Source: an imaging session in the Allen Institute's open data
# Two cells that fire when their neighbours fall quiet, and the border of layers 4 and 5 in mouse visual cortex

Among about 1,100 neurons watched for an hour in one mouse's primary visual cortex, two behaved as a photographic negative of the rest. Running roughly doubled the population's activity under most visual stimuli, and it silenced these two. When the mouse sat still, the population fell into brief lulls, and the two cells fired together inside them.

They lay at the bottom of a volume that appears to cut obliquely through the border between layer 4, the main recipient of visual signals from the thalamus, and layer 5, a main source of cortical output. The two layers could therefore be compared at the same moments. They rose and fell together with the animal's state and with the time since a stimulus began. They differed in what they made of the picture: a screen-filling pattern left layer 4 weakly active, while layer 5 answered it briskly.

## The tissue and the experiment

The mouse, a four-month-old male from the Allen Institute's V1 Deep Dive project, carried the calcium indicator GCaMP6s under genetic control aimed at excitatory neurons. Six planes, 338 to 418 µm deep, were each imaged six times a second. Many neurons showed up in several planes, and 1,984 outlines came down to 1,085 cells. "Activity" here means the summed size of a cell's calcium events, with the glow of the surrounding tissue removed. It follows bursts of spikes better than single spikes.

In the upper planes, small, tightly packed cell bodies filled one side of the field, and cells about 30% wider filled the other. The large cells took over the field as the planes went deeper. I call the 381 cells on the small side layer 4 and the 574 on the large side layer 5, leaving 130 at the border unassigned. These names rest on size and depth alone.

The mouse had no task and was free to run. In separate blocks it saw drifting stripes (gratings), either filling the screen or confined to a 30° patch. It also saw flashed spots, flashed photographs, a 30-second film shown 30 times, and five minutes of grey. It ran for 35% of the session, but for 88% of the time that full-screen gratings were on.

The ordinary visual properties were in place. About two thirds of the cells in each layer distinguished among gratings, 70% followed the film repeatably, and 26% had a receptive field (a responsive region of the screen) that the spots could map. Ninety percent passed at least one of these tests against shuffled data.

## Two deep cells fire in the population's lulls

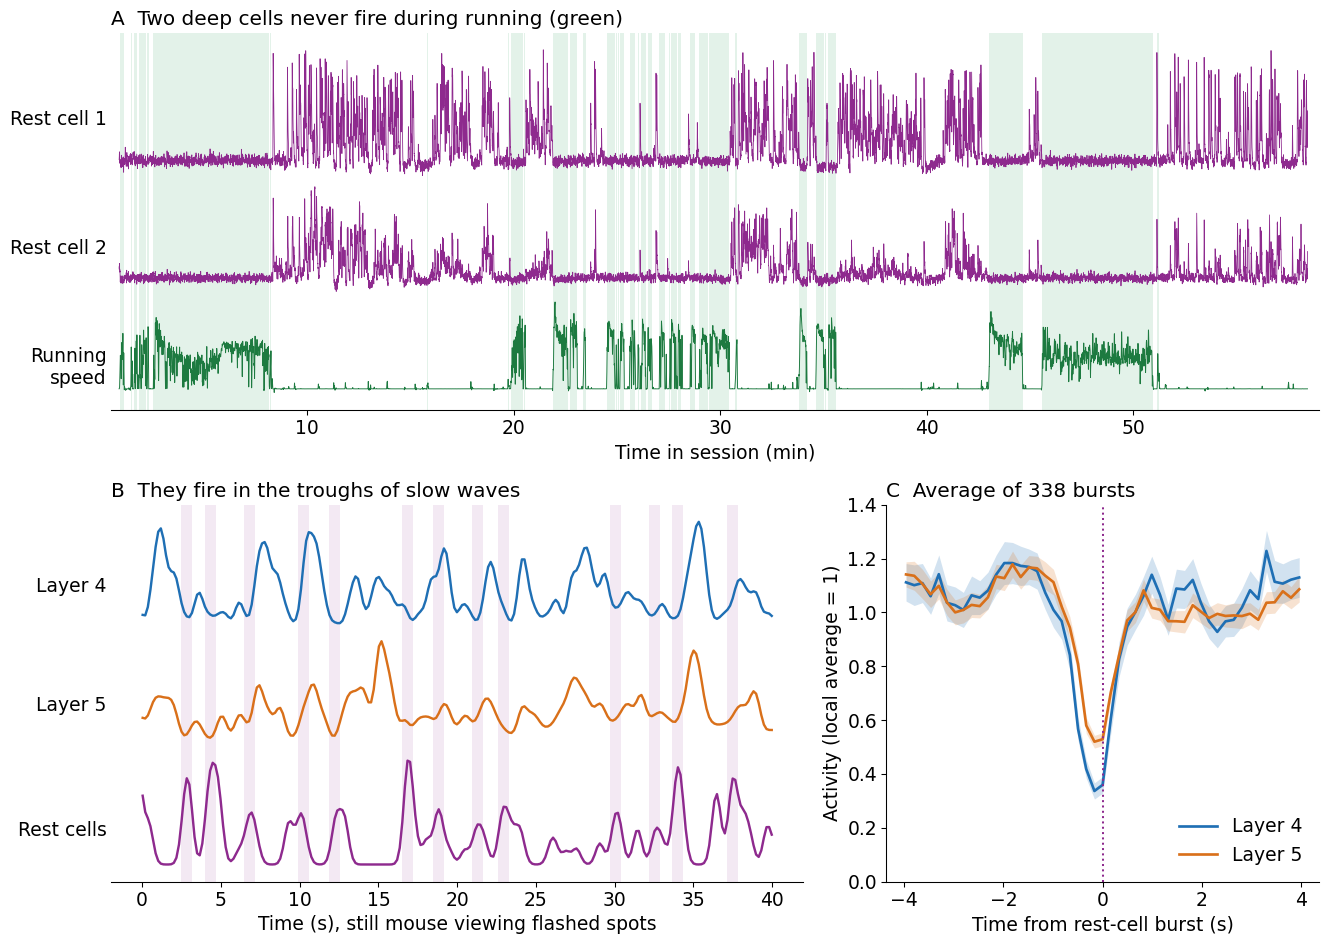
The two unusual neurons, which I will call rest cells, had about 410 and 330 bouts of activity during the session. In 19 minutes of running, both were essentially silent (panel A). They were active at rest whether the screen showed spots, photographs, the film, a grating patch or plain grey. Neither had a receptive field that the spots could map, and in the film they favoured the moments that drove other cells least. They were two separate, rounded cell bodies, roughly a tenth of a millimetre apart, and both were among the deepest 4% of cells relative to the layer border.

At rest they fired together. Their correlation was 0.57, whereas the typical pair's was near zero. They also ran against the crowd. Ninety-seven percent of cells tended to rise and fall with the population, and these two were the most strongly opposed to it. Around their 338 large bursts, layer 4 activity dropped by 49% and layer 5 activity by 37%, in a dip lasting about a second (panel C). Randomly displaced burst times gave changes of no more than about 5%. The dip appeared under every stimulus seen at rest, and on the grey screen.

The lulls cut into visual responses. With the mouse still, layer 4 was about 30% less active in response to the grating patch on trials when the rest cells were firing than on trials when they were silent. The pupil was also smaller on those trials, so the cells probably mark moments of low arousal.

Removing a dimming background can make a cell seem to brighten, but that is not the explanation here. The cells' uncorrected fluorescence rose by 79% and 31% of baseline during bursts, while their surroundings dimmed by 2%. Their transients had the fast rise and slow decay of ordinary neuronal signals, and they came while the wheel was still.

Similar neurons are known from electrode recordings. Senzai, Fernandez-Ruiz and Buzsáki (2019) found five cells in deep mouse visual cortex that fired during the silent "down states" of sleep and were anticorrelated with other neurons in waking too. Later work identified down-state-active cells as a type of inhibitory interneuron (Valero and colleagues, 2021). My guess is that the rest cells belong to this family. Two things count against it: the published five lay in layer 6, and the label used here should mark excitatory cells. Either the label reached a few interneurons, or some excitatory cells can behave the same way.

The population's fall led the rest cells' rise by about 0.15 seconds, roughly the interval between two images. That fits the idea that a lull releases them, perhaps by withdrawing inhibition that the active network normally supplies. The lead is too small, however, for calcium signals to settle which comes first.

## The resting cortex swells and subsides every few seconds

When the still mouse watched spots or photographs changing about three times a second, the population swelled and subsided roughly every three and a half seconds (panel B above). Both layers took part, with a correlation of 0.72 at this timescale. From trough to crest, activity changed 2.7-fold in layer 4 and 2.0-fold in layer 5. The rest cells moved in opposite phase, with a correlation of about −0.6.

The rhythm was very loose: activity correlated at most 0.15 with itself one cycle later. The preferred period stood out during the long series of photographs, and only weakly during spots. No such peak appeared on the grey screen, during the film, or during the two minutes or so of running with flashed stimuli. Yet the flashes did not create the swings. On grey, the much lower activity fluctuated by a similar proportion, though the layers were less closely coupled (correlation 0.4).

The content of the images did little to set the timing. The positions of the spots predicted none of it, and repeats of the same photograph sequence produced waves that correlated only 0.15 on average. Nor was it a beat between the flashes and the microscope's scanning, which could account for at most 7% of it. The pupil, filmed separately, followed the swings and tended to be widest about a second after a crest.

A resting cortex under steady bombardment thus seems to alternate between receptive and unreceptive spells on its own schedule. In other experiments, visual stimuli set off short bouts of a 3–5 Hz oscillation that reduce the responsiveness of cortical neurons (Einstein and colleagues, 2017). Each trough here might be one such bout, followed by a recovery period. This is a guess, because the imaging was too slow to see that oscillation.

## A large pattern suppresses layer 4 more than layer 5

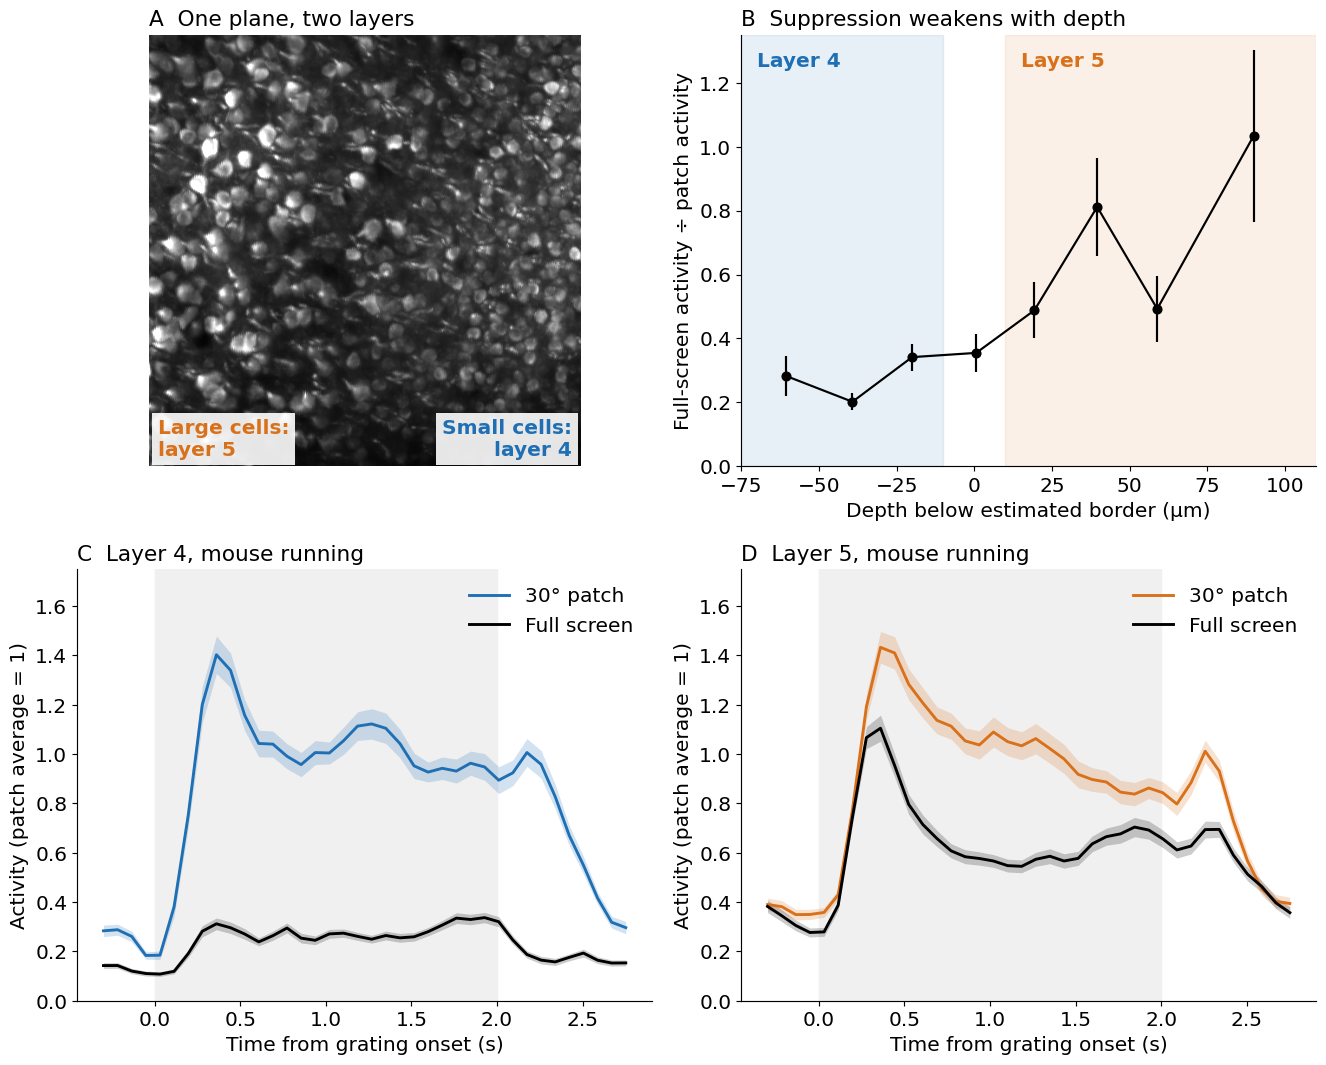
A full-screen grating contains the patch and much more, yet it drove the cells less. This is surround suppression, by which cortex discounts a pattern that simply continues beyond a cell's receptive field. Comparing only trials on which the mouse ran, layer 4 activity under the full screen was 27% of its activity under the patch (95% interval 24–30%). In layer 5 it was 67% (60–75%). Suppression weakened, unevenly, with depth below the border (panel B).

Layer 4 was fairly uniform: 63% of its cells were at least twice as active with the patch, and 11% with the full screen. Layer 5 was split, with 40% favouring the patch and 36% the full screen. These preferences held when the gratings returned more than half an hour later (rank correlation 0.73 in layer 5). Two of the busiest layer 5 cells marked the extremes. One fired strongly to full-screen gratings and photographs but gave no event in 78 running trials with the patch. The other responded to the patch and was over a hundred times more active during flashed spots than during full-screen gratings or the film.

The timing differed too (panels C and D). Layer 4 was suppressed from the start, reaching only 25% of its patch activity in the first 0.4 seconds. Layer 5 initially reached 87%, and only afterwards fell to 62%.

The gap between layers survived matching for running speed, signal quality and position in the imaged field. One result does qualify it. The two groups of cells looked at parts of the screen roughly 10° apart, and the patch suited layer 4 better. Among cells with a mapped receptive field near the patch centre, the figures were much closer: 21–28% in layer 4 and 35–45% in layer 5, depending on how the maps are aligned to the screen. Much of layer 5's advantage therefore comes from cells whose fields were off-centre or could not be mapped with small spots. Such cells may be gathering input from outside the patch, and need not be immune to suppression.

In upper cortical layers, somatostatin interneurons pool activity over a wide area and supply surround suppression (Adesnik and colleagues, 2012). Similar inhibition, together with suppression inherited from the thalamus, could restrain layer 4. Layer 5's brisk opening response is hard to explain as a copy of the weakly active layer 4 beside it. It may draw on direct thalamic input or on connections from farther across the cortex.

## Both layers are sparse, but layer 5 is more dependable

The median cell had two bouts of activity a minute, 1.2 in layer 4 and 2.7 in layer 5. In a typical second 5% of cells were active, and in the busiest second of the hour only 21%. Bouts varied widely in size. A typical cell's largest was about seven times its median, and its largest tenth supplied 30% of its activity. Across the population, the busiest tenth of cells supplied 35%.

Cells that followed the film confined their activity to a few moments. Their sparseness was about 0.88 in both layers, on a scale where 0 is even activity and 1 is activity at a single moment. The layers differed in whether a cell turned up for its moment. The median layer 5 cell fired at its favourite point on 67% of showings, and the median layer 4 cell on 27%, judged on showings not used to choose that point. The pattern across all cells identified the correct second of the film 95% of the time, against 3% by chance.

The difference in reliability remained among cells of similar signal quality, whereas much of the difference in bout rate disappeared. Layer 5 pyramidal cells are known to fire bursts when input to their upper and lower dendrites coincides (Shai and colleagues, 2015), and bursts are what calcium imaging sees best. Layer 5 may therefore turn a favoured scene into a burst more dependably. Layer 4 could be responding just as regularly with single spikes that went unseen.

## Each change of stimulus opens with a surge that fades within a minute

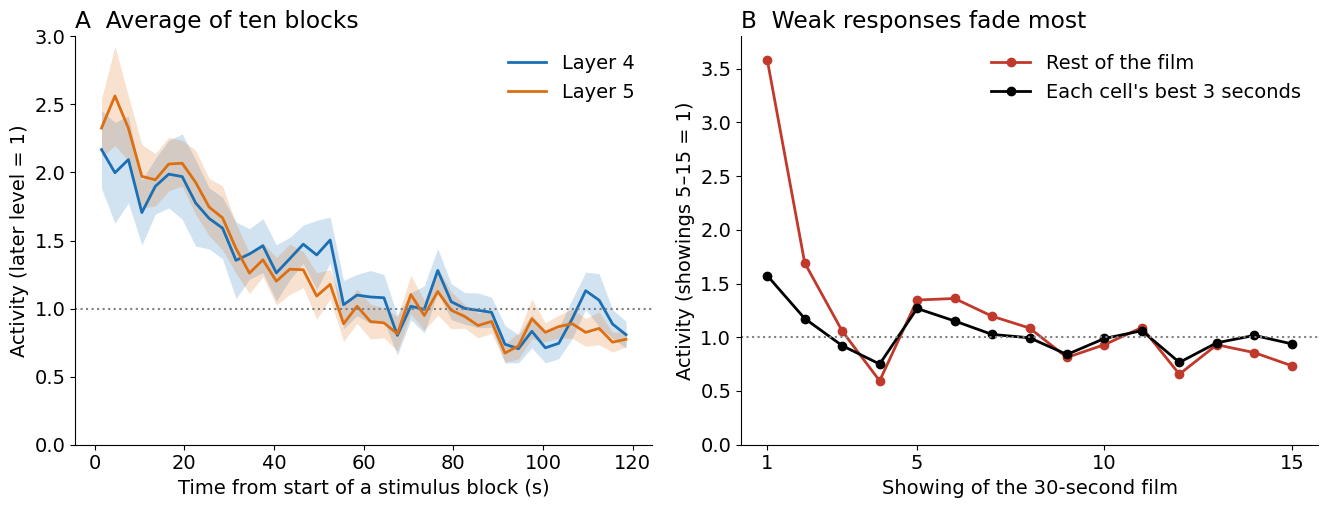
In all ten stimulus blocks, the population was more active in the first 15 seconds than after the first minute, by factors of 1.3 to 3.3. The excess decayed with a time constant of about 30 seconds (95% interval 24–40), and on average was of similar proportion in the two layers (panel A). It returned with each new block, so bleaching of the indicator cannot explain it.

Arousal explains part. Both full-screen blocks set the mouse running, and the start of a run can bring a fading surge of its own, 1.8-fold in one long run that began mid-block. But allowing for running, its onset and pupil size only lowered the average surge from 2.1-fold to about 1.8-fold. In three blocks that opened with the mouse already running, early activity was 1.2, 1.7 and 2.3 times that during later running. In a block of spots that the mouse sat through, layer 5 surged 1.9-fold, although layer 4 barely changed.

The fading changed what cells responded to. On the film's first showing, cells were 1.6 times as active as later during their best three seconds, but 3.6 times as active during the rest of the film (panel B). The share of activity falling in those best seconds rose from 40% on the first showing to about 60% on later ones. Most of the change was over by the third showing. The fifteenth showing, with the same mean running speed and pupil size as the first, drew about a third as much activity.

Adaptation over tens of seconds is established in mouse visual cortex (Chaloner and Cooke, 2022). Here it cut weak responses proportionally more than strong ones, as a slowly rising firing threshold or slowly building inhibition would. It need not reflect true novelty, since a smaller surge came back when the same film returned 21 minutes later.

## Running amplifies what is on the screen

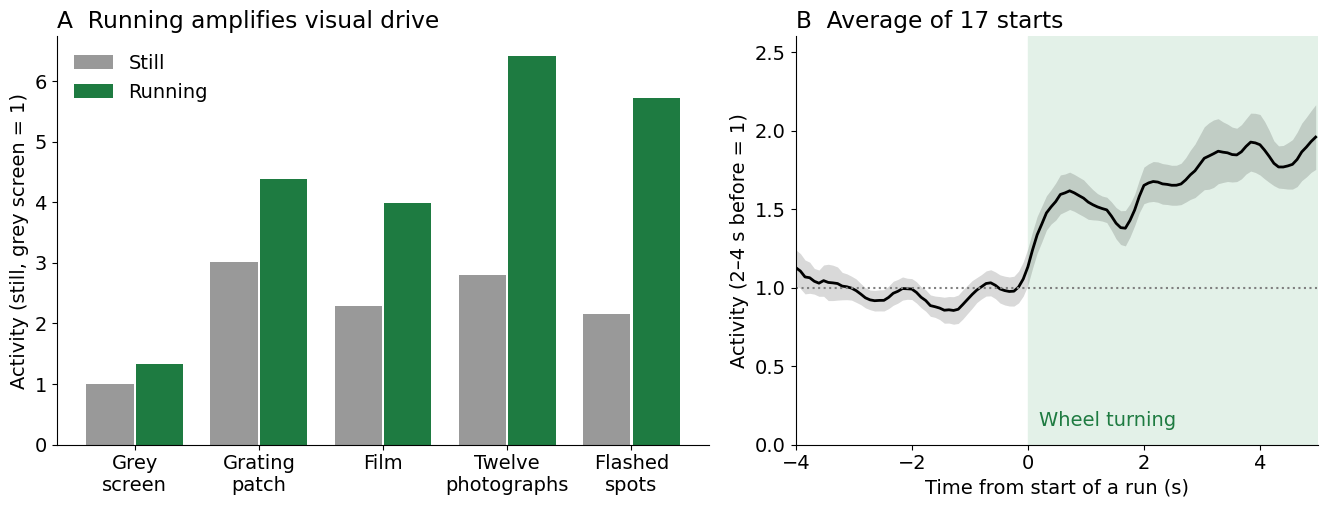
Running multiplied population activity by 1.5 during the grating patch, 1.7 during the film, 2.3 during a repeating set of twelve photographs and 2.6 during flashed spots (panel A). Full-screen gratings gave only about 1.2, in the one short stretch when the mouse alternately ran and rested. On a grey screen, the factor was 1.3, from a low starting level, although the mouse was running at about 40 cm/s. That last figure rests on just 24 seconds between blocks, when the cells may still have been adapted. It nonetheless suggests that running mainly scales visual input and supplies little drive of its own. It also argues against brain movement as the source of the increase.

The gain was not fixed. In one long run with the patch, it fell from 3.3 in the first ten seconds to 1.7 after half a minute. Layer 4's overall gain was steady across the two patch blocks (1.7 and 1.9), while layer 5's was not (1.0 and 1.7).

Enhancement by running is well known (Niell and Stryker, 2010) and is attributed partly to interneurons that inhibit other interneurons (Fu and colleagues, 2014). This session suggests a further contribution: running removes the lulls that the rest cells mark. Leaving those lulls out of the resting periods lowered the gain for spots from 2.6 to 1.9. Flashed stimuli may also owe some of their large gain to the shortness of the runs made during them. Running and pupil dilation went together, so the effects of movement and arousal cannot be separated here.

## Visual cortex gives little warning of a run

Across 17 clean starts from rest, population activity rose 1.5-fold in the first second of running, and it rose on 16 of the 17 (panel B). After three seconds it was about 1.9 times its resting level. In the second before the wheel first moved, it was still at baseline. The pupil did not widen beforehand.

The rest cells gave no dependable warning either. Before some runs they had been silent for over a minute, but before four they were active within half a second of the first step. The circuit could thus pass from a lull to its running state in about a second. That speed suits a signal, perhaps acetylcholine or input from the thalamus, that arrives along with the command to move. With so few starts, a small earlier signal remains possible.

## What to take from one mouse

The best-supported results here are the strong suppression of layer 4 by large patterns, the half-minute fading after each change of stimulus, and the amplification of vision by running. Each rests on hundreds of cells and on repeated blocks. The rest cells are only two, and their identity is unknown. Their behaviour was nevertheless consistent over hundreds of bursts, and it shows that a cortex which falls briefly quiet can contain a few neurons firing hard.

